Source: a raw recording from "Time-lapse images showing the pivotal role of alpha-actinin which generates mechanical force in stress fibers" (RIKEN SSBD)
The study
The authors use mouse C2C12 myoblasts expressing either an shRNA against all four isoforms of the actin crosslinker alpha-actinin (a knockdown) or a non-targeting shRNA. They record stress fibers by confocal time-lapse and FRAP, and sparse cells by phase contrast on fibronectin-coated glass or soft gel.

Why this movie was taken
It is one of several single-cell migration recordings collected so that control and knockdown cells can be compared on the two substrates. This one shows live control cells (non-targeting shRNA), seeded sparsely on a 2.3 kPa fibronectin-coated polyacrylamide gel and grown overnight. Single panel, grey phase contrast (Nikon BioStation IM, 37 C, 5% CO2), no fluorescence. 25 frames, 10 min apart, 0 to 240 min; 0.441 µm per pixel, field 353 x 265 µm. No stimulus or drug is recorded. Seven focal planes 2 µm apart were taken; one is shown per frame, and the chosen plane changes at frame 7 (60 min), so a step in focus or halo there comes from processing. Fixed contrast, so bright halos can clip; no drift or background correction. Whole-field brightness changes are probably instrumental, and stationary blurred rings or shading probably out-of-focus material or optics (both inferred).

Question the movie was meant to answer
How, if at all, do control cells change shape and position on a soft substrate over 4 h?

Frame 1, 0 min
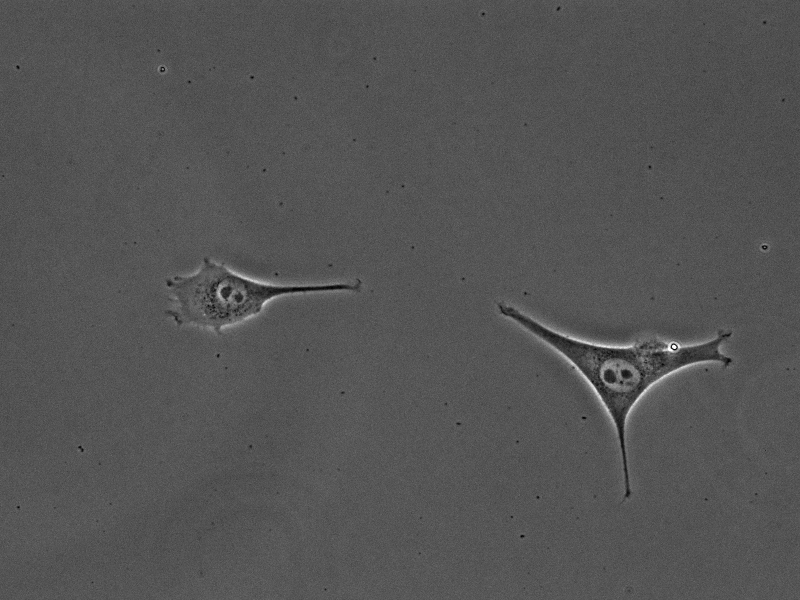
These two C2C12 myoblasts, mononucleate muscle precursors with no contact between them, crawl by pulling on fibronectin through integrin adhesions. From other work, actin polymerisation pushes the front out, adhesions anchor it, and myosin II contracts the actin network to haul the body forward and detach the rear. Alpha-actinin crosslinks the filaments so that stress fibers can carry and pass on that tension. It should be intact in these non-targeting controls, so the movie gives the baseline for how such cells change shape and move on a gel that yields under their pull.

Both cells are well spread and anchored. The left cell looks polarised: a broad, thin lamella with several small ruffled tips lies on one side of the nucleus, and a tail about 40 µm long, still attached at its tip, extends from the other. It is probably set to move away from its tail, but one frame cannot show direction. The right cell has three arms and smoothly concave edges between them, the shape expected when cortical tension is held by a few end adhesions. Its forked, ruffled arm may be the most active, while the thinnest resembles a tail. Each nucleus holds two large nucleoli, and neither cell is rounded for division. Phase contrast shows neither stress fibers nor adhesions, so tension is inferred from shape.

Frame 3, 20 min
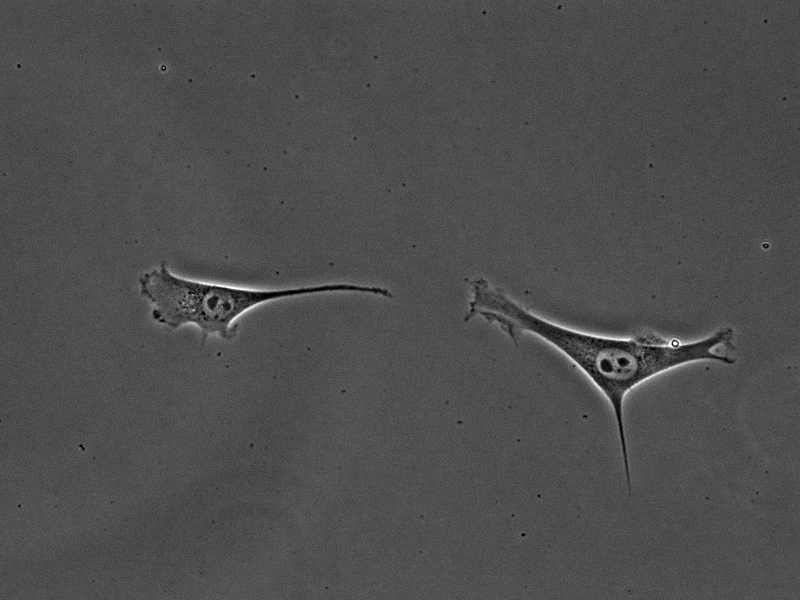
Both myoblasts protrude faster than they relocate, with new fronts extending while their older attachments mostly hold. The left cell advances its lamella about 11 µm, and its nucleus follows by roughly 7 µm. Its "tail" is not simply a trailing tail: the tip crawls about 14 µm the other way, so the cell is pulled out from about 85 to 110 µm long. Passive stretching would not carry the tip outward, so actin-driven protrusion with new adhesion at both ends is more likely.

In the right cell, the arm facing its neighbour, not the forked arm favoured earlier, is the most active. Its narrow tip fans into a thin lamella by 10 min, then gains ruffles along its side, reaching about 15 µm farther. The forked arm stays put, with a thin sheet now partly bridging its prongs. The thin tail loses its small foot and tapers to a fine point. Its tip pulls in only slightly while the nucleus shifts about 5 µm away, so the tail is being drawn out under contractile tension and its adhesion is probably weakening.

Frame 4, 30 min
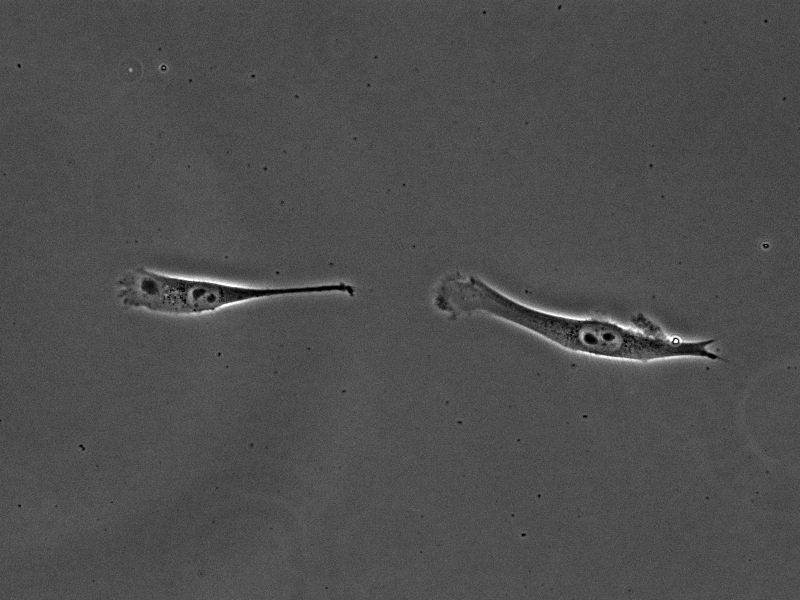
The right myoblast drops one of its three anchors and becomes bipolar. Its thin tail, about 40 µm long at 20 min, is gone, and the body straightens along the two remaining arms. The nucleus shifts about 14 µm, mostly away from the lost tail, and elongates along the cell. Tail adhesion probably failed under myosin II contraction, as its tapering suggested, leaving tension along one axis. The lamella facing the left cell advances about 14 µm and rounds into a ruffled fan, while the forked arm pulls in about 8 µm, leaving a fine retraction fibre. A ruffling patch enlarges opposite the lost tail.

The left myoblast also commits to one direction. Its lamella advances about 10 µm and its nucleus about 7 µm, its side protrusions withdraw, and its tail shortens by about 17 µm to a blunt, hooked tip. The tail's outward crawl was therefore temporary, and it now acts as a rear. Both cells move the same way without touching, so coincidence is possible.

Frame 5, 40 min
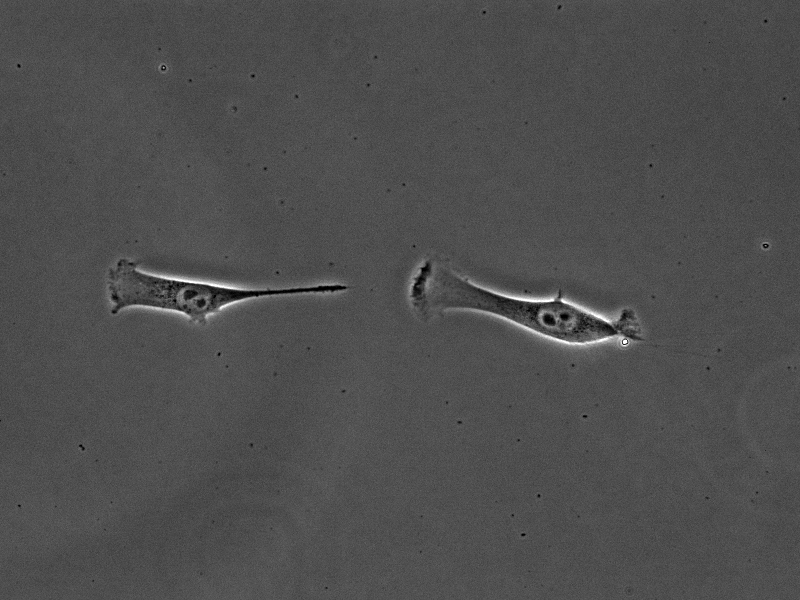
The right myoblast completes a rear release: its forked arm lets go and the body is hauled toward the leading lamella. The former arm end retreats about 33 µm, the nucleus follows by about 21 µm and the front advances only about 10 µm, so the cell shortens from about 130 to 105 µm. This gradient fits myosin II contraction and elastic recoil against a firmly attached front better than frontal protrusion alone. Fine retraction fibres mark the abandoned attachment. A small refractile particle travels about as far as the nucleus, so it is probably stuck to the cell surface. The side ruffle lags behind and is now the small fan at the rear. The front broadens and a dense ruffle runs along it, probably membrane and actin folding upward.

The left myoblast shows the opposite balance. Its front widens but gains only about 4 µm and its nucleus moves about 5 µm; its tail loses the hook but barely retracts, so rear adhesion probably holds it back.

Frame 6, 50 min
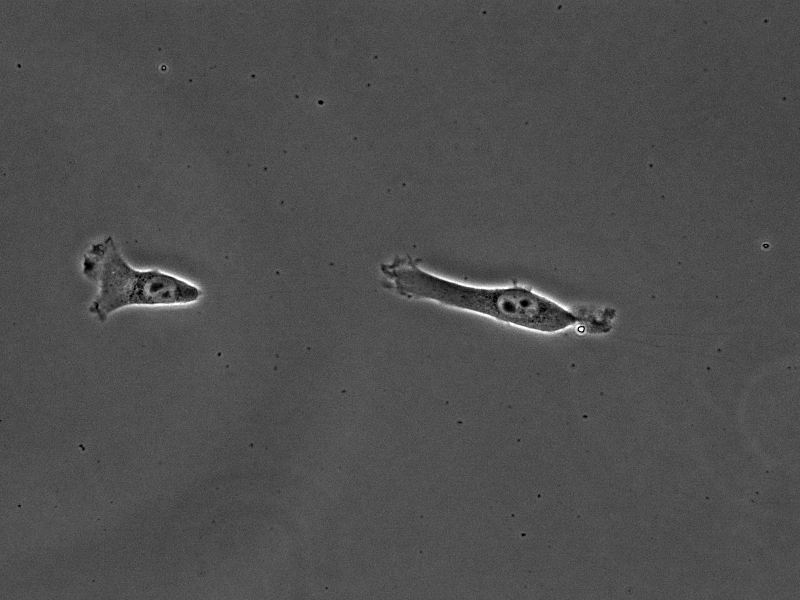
The left myoblast's rear adhesion gives way and its tail collapses into the body. The tail tip retreats about 65 µm while the nucleus advances about 15 µm and the front about 11 µm, halving the cell from about 105 to 50 µm. This supports the earlier idea that rear adhesion was holding it back. Stored tension and myosin II contraction probably drove the recoil; 10 min sampling hides its true speed. The body becomes a blunt wedge with the nucleus near the rear, and the lamella spreads from about 24 to 36 µm wide with ruffles at both corners. Some of that spreading may be fed by membrane and cytoplasm from the tail.

The right myoblast now glides at nearly constant length. Its front advances about 13 µm, its nucleus about 17 µm and its rear about 12 µm. The broad front narrows into ragged ruffled prongs, so protrusion is breaking into local patches. The rear fan lags behind the body and still ruffles, so it is probably both weakly attached and actin-active, not just a passive remnant.

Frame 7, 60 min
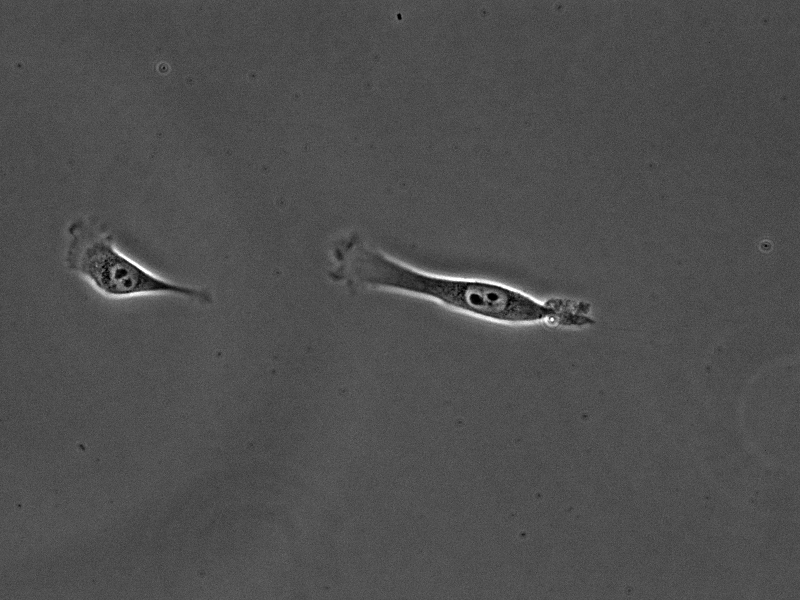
The left myoblast starts a new crawling cycle: its recoiled rear holds the gel again while the body moves on. The nucleus advances about 18 µm, yet the rear tip shifts about 4 µm the other way, drawing the blunt end into a thin, faintly splayed tail. The cell lengthens from about 50 to 70 µm. New adhesion at the rear, perhaps with slight protrusion, explains this better than passive trailing. One lamella corner withdraws into a smooth edge while the other advances about 8 µm, so the cell turns as protrusion concentrates there.

The right myoblast's even glide ends as its front outpaces its rear: about 22 µm for the front, 14 µm for the nucleus and 9 µm for the rear, stretching it to about 120 µm. Tension is probably building again. The ruffled rear fan persists, and the particle still travels with the body. The softer-looking fronts reflect the focal-plane change, not lamella loss.

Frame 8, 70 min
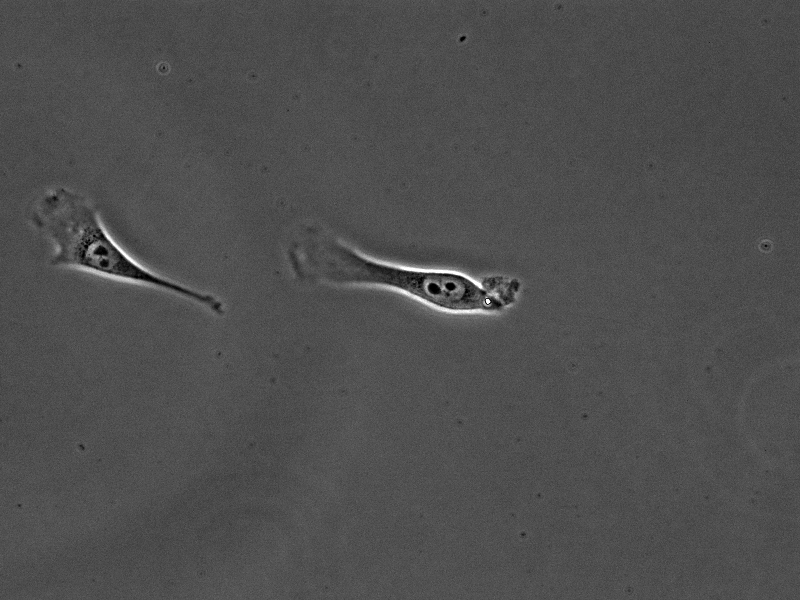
The right myoblast's rear lets go again, discharging the tension proposed at 60 min. The rear margin comes forward about 33 µm while the nucleus and front each advance 18 to 19 µm, so the cell shortens from about 120 to 100 µm. The rear fan loses its pointed end and compacts into a dense, ruffled clump. The attached particle moves about 30 µm, ending closer to the nucleus, so the cell surface at the rear is being drawn in too. Contraction against a weakly adhesive rear probably drives this, while the front keeps protruding.

The left myoblast is in the opposite phase, stretching from about 70 to 93 µm. Its lamella enlarges and advances about 15 µm and its nucleus about 13 µm, yet the tail tip creeps another 7 µm outward and thickens into a knob. This repeat strengthens the case for some protrusion and fresh adhesion at the rear. The cells remain separate, with the gap narrowed to roughly 40 µm.

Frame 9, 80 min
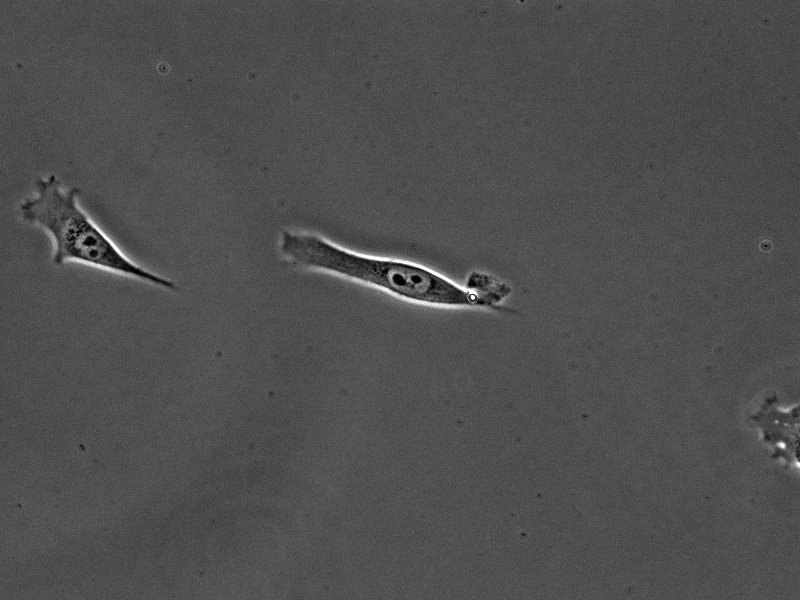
The two cells swap phases again: the left myoblast now releases its rear. Its tail tip comes in about 22 µm, ending the outward creep, and loses its knob for a fine point. The nucleus advances about 7 µm and the front only about 5 µm, so the cell shortens from about 93 to 76 µm. The lamella breaks into small ruffled prongs with a concave edge reaching down to a fixed corner, as expected if a few adhesions hold while the membrane between them pulls in.

The right myoblast's broad lamella collapses to roughly half its width and gains only about 5 µm, probably because protrusion there has stalled. Its nucleus still moves about 16 µm, but the rear clump and particle follow by only 6 to 7 µm. The rear draws out a fine process, so it probably grips again and resists the pull.

A third, ruffled cell appears at the field edge, probably by crawling in, too far away for contact.

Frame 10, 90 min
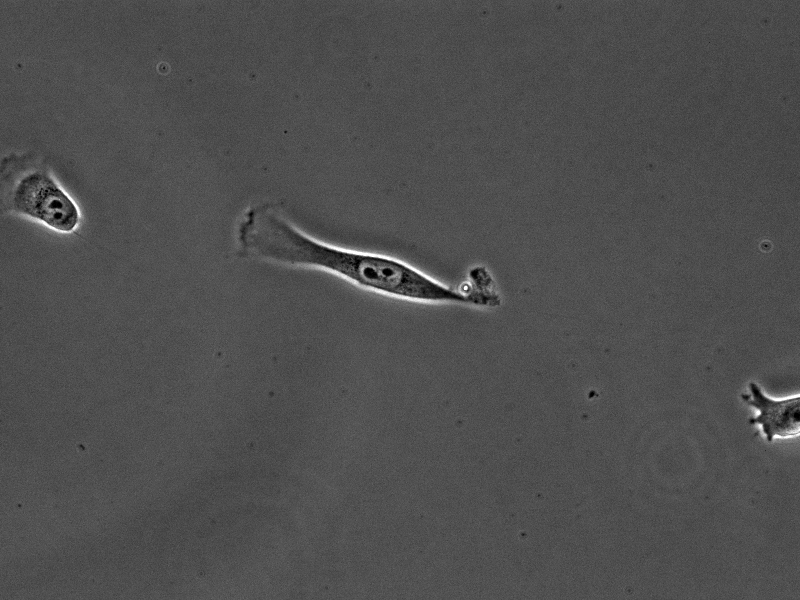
The left myoblast completes the release begun at 80 min: its remaining tail collapses into the body. The rear comes in about 50 µm while the nucleus advances about 21 µm, leaving a smooth, blunt rear close behind the nucleus and a fine retraction fibre on the gel. This repeats the 50 min collapse, supporting a cycle of tail stretching, adhesion failure and probable myosin II-driven recoil. Its ruffled front now reaches the field edge, so total length can no longer be measured.

The right myoblast restarts protrusion. Its front gains about 20 µm and fans out again with a dense ruffle along the edge, so the 80 min collapse was a pause. The nucleus follows by about 13 µm, but the particle moves only about 5 µm, and the cell lengthens from about 110 to 119 µm. The fine rear process draws back into the clump, so its grip was brief, though the rear still lags.

The third cell brings more of its body into view behind short prongs, supporting entry by crawling.

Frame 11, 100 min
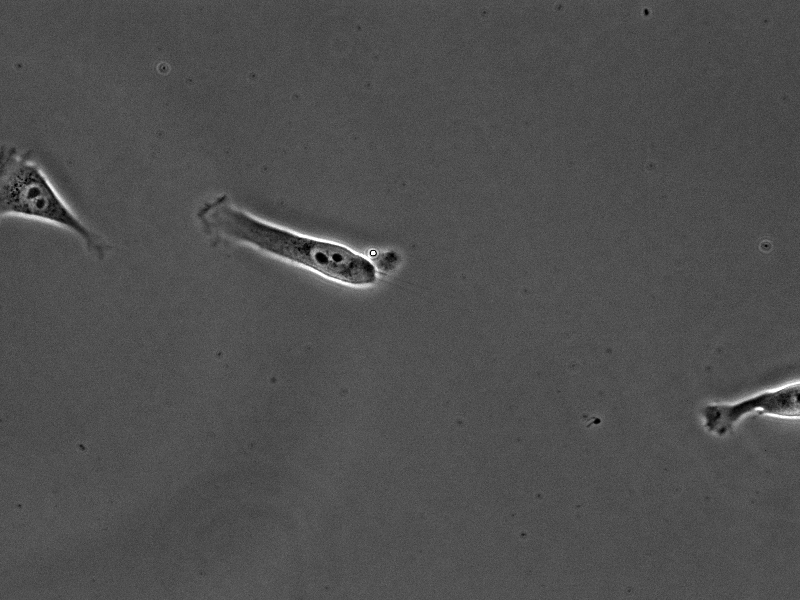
The right myoblast pulls its lagging rear in and stays polarised. Its rear clump comes forward about 47 µm and the particle about 43 µm, while the nucleus advances about 23 µm and the front about 19 µm, so the cell shortens from about 119 to 92 µm. As in its earlier releases, this gradient fits probable myosin II contraction against a front that holds and still protrudes. The tapered rear becomes blunt, fine retraction fibres mark where it was attached, and the clump shrinks to a rounded remnant beside it, probably with little grip left.

The left myoblast re-enters its stretching phase. Its nucleus advances about 10 µm while a new tail extends about 15 µm the opposite way, roughly along the retraction fibre seen at 90 min. The splayed tip again favours active rear protrusion over passive drag.

The third cell gathers its several prongs into one arm with a ruffled end, reaching about 20 µm farther inward and confirming that it is crawling in.

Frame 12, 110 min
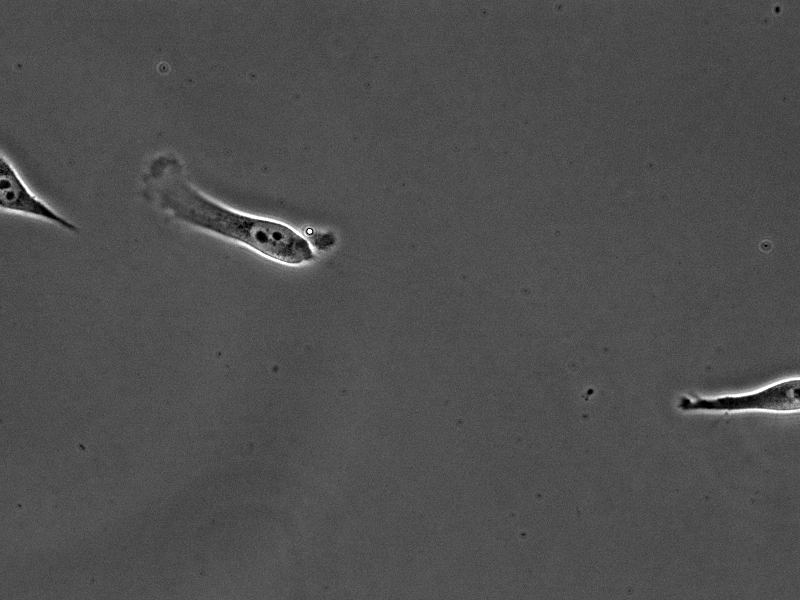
The right myoblast now moves as a unit, with rear retraction keeping pace with frontal protrusion. Front, nucleus, blunt rear and particle each advance about 28 to 30 µm, the nucleus's largest step so far, so length stays near 92 µm. The rear clump travels just as far, supporting weak grip on the gel and showing that it is still tethered to the cell. With little rear resistance, traction at the front can probably move the whole body. The lamella widens into a thin fan whose ruffled corner juts about 20 µm off the body's long axis, bending the front and perhaps starting a turn before any contact with the left cell.

The left myoblast's rear protrusion ends: its tail loses the splayed tip, tapers to a point and follows by about 16 µm as the nucleus advances about 13 µm.

The third cell's arm extends about 10 µm but its fan narrows to a small ruffled tip. Its nucleus hardly shifts at the field edge, so this is mainly stretching.

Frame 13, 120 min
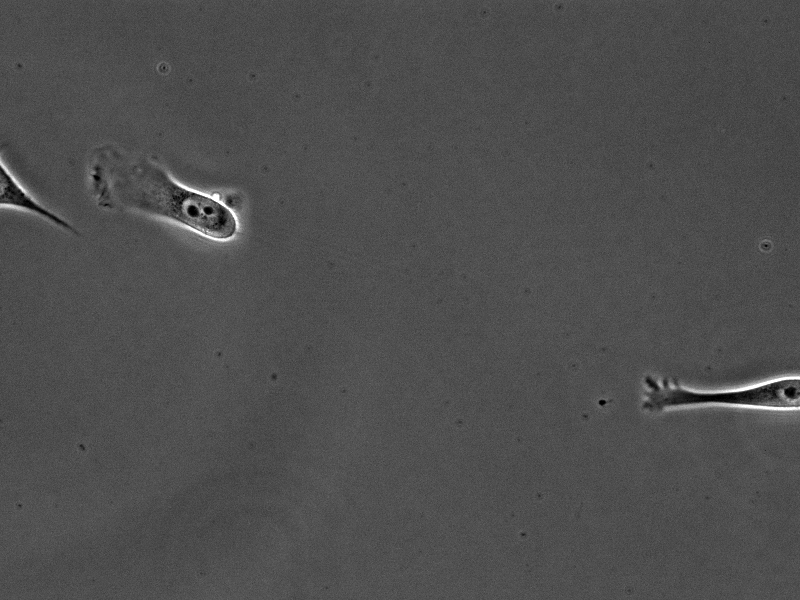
The right myoblast shifts from gliding to rear-led contraction, its nucleus taking its largest step so far. Nucleus and blunt rear both advance about 33 µm against 24 µm at the front, so the body, leaving out the clump, shortens from about 84 to 72 µm. Particle and clump both come forward about 44 µm, from the rear tip to beside the nucleus, so surface material is being gathered forward relative to the body, probably by rear cortical contraction. Cytoplasm pushed forward may help fill the lamella, which broadens into a thin sheet. Its densest ruffle now faces the left cell rather than the side corner, so the turn suggested at 110 min has not continued.

The left myoblast's tail grips again: its tip barely moves while the nucleus leaves view, drawing the tail thinner. The right cell's front is about 15 µm away, still without contact.

The third cell renews protrusion, its arm reaching about 16 µm farther and splaying into ruffled fingers, while its nucleus follows only about 4 µm.

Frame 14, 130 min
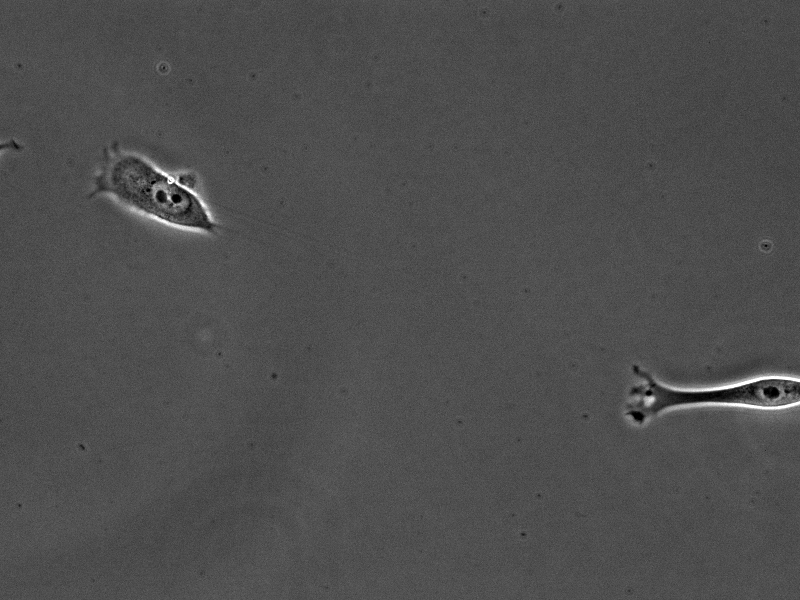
The right myoblast loses its broad lamella and stalls at the front while its body keeps coming. The thin sheet gives way to thick, granular cytoplasm edged by a few short spikes. The nucleus advances about 16 µm, the rear about 11 µm and the front hardly at all, so the cell shortens from about 70 to 57 µm. Protrusion has probably stopped as contraction continues, with the spikes marking the last front adhesions. Its rear sharpens to a point where fine retraction fibres trail, so some grip has returned there, while clump and particle travel about 20 µm.

The left myoblast pulls its gripping tail away; only a small, splayed process remains in view, possibly the displaced tail or a new protrusion. The cells are about 37 µm apart. Brief contact between frames could have triggered the front's collapse, but none is seen, and this lamella also collapsed at 80 min.

The third cell's nucleus now follows by about 8 µm as its front gains about 7 µm and splits into two main prongs. A dark particle ahead of it is gone, perhaps picked up by the dense lower prong.

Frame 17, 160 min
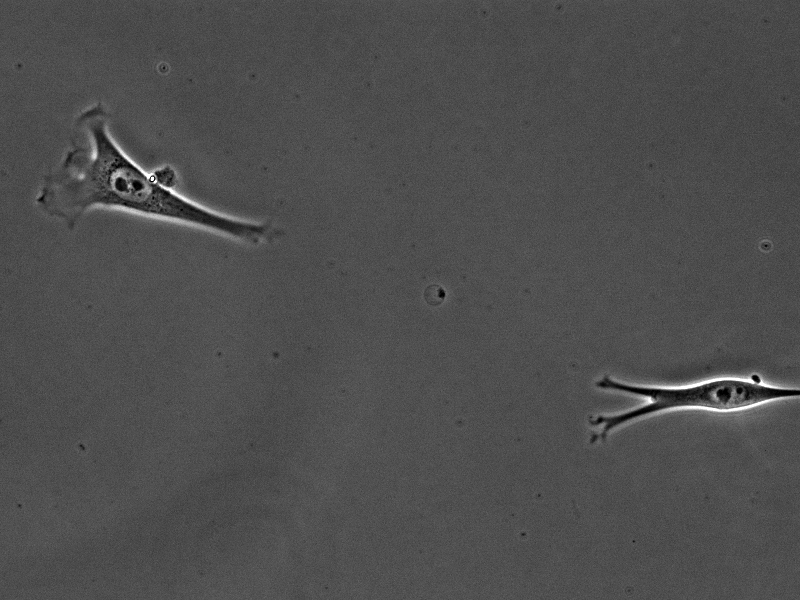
The right myoblast breaks its stall by protruding from both ends, stretching from about 57 to 110 µm. Its rear acts first: over the first 10 min it grows about 15 µm backward along the retraction fibres, then pauses, then gains another 15 µm with a splayed tip, so this is probably actin-driven regrowth on remaining adhesive footholds. The front stays put at first, reaches out in prongs by 150 min, then fills into a broad, ruffled lamella about 24 µm ahead, with a second arm to one side. The nucleus advances only about 18 µm in 30 min, as expected when opposed anchors share the pull. The cell does not reverse, which weakens the contact-repulsion idea; the neighbour's small process left view by 140 min.

The third myoblast crawls in steadily, front about 16 µm and nucleus about 19 µm. Its two prongs lengthen while the cleft between them holds still, so protrusion is confined to their tips, and its rear narrows into a tail.

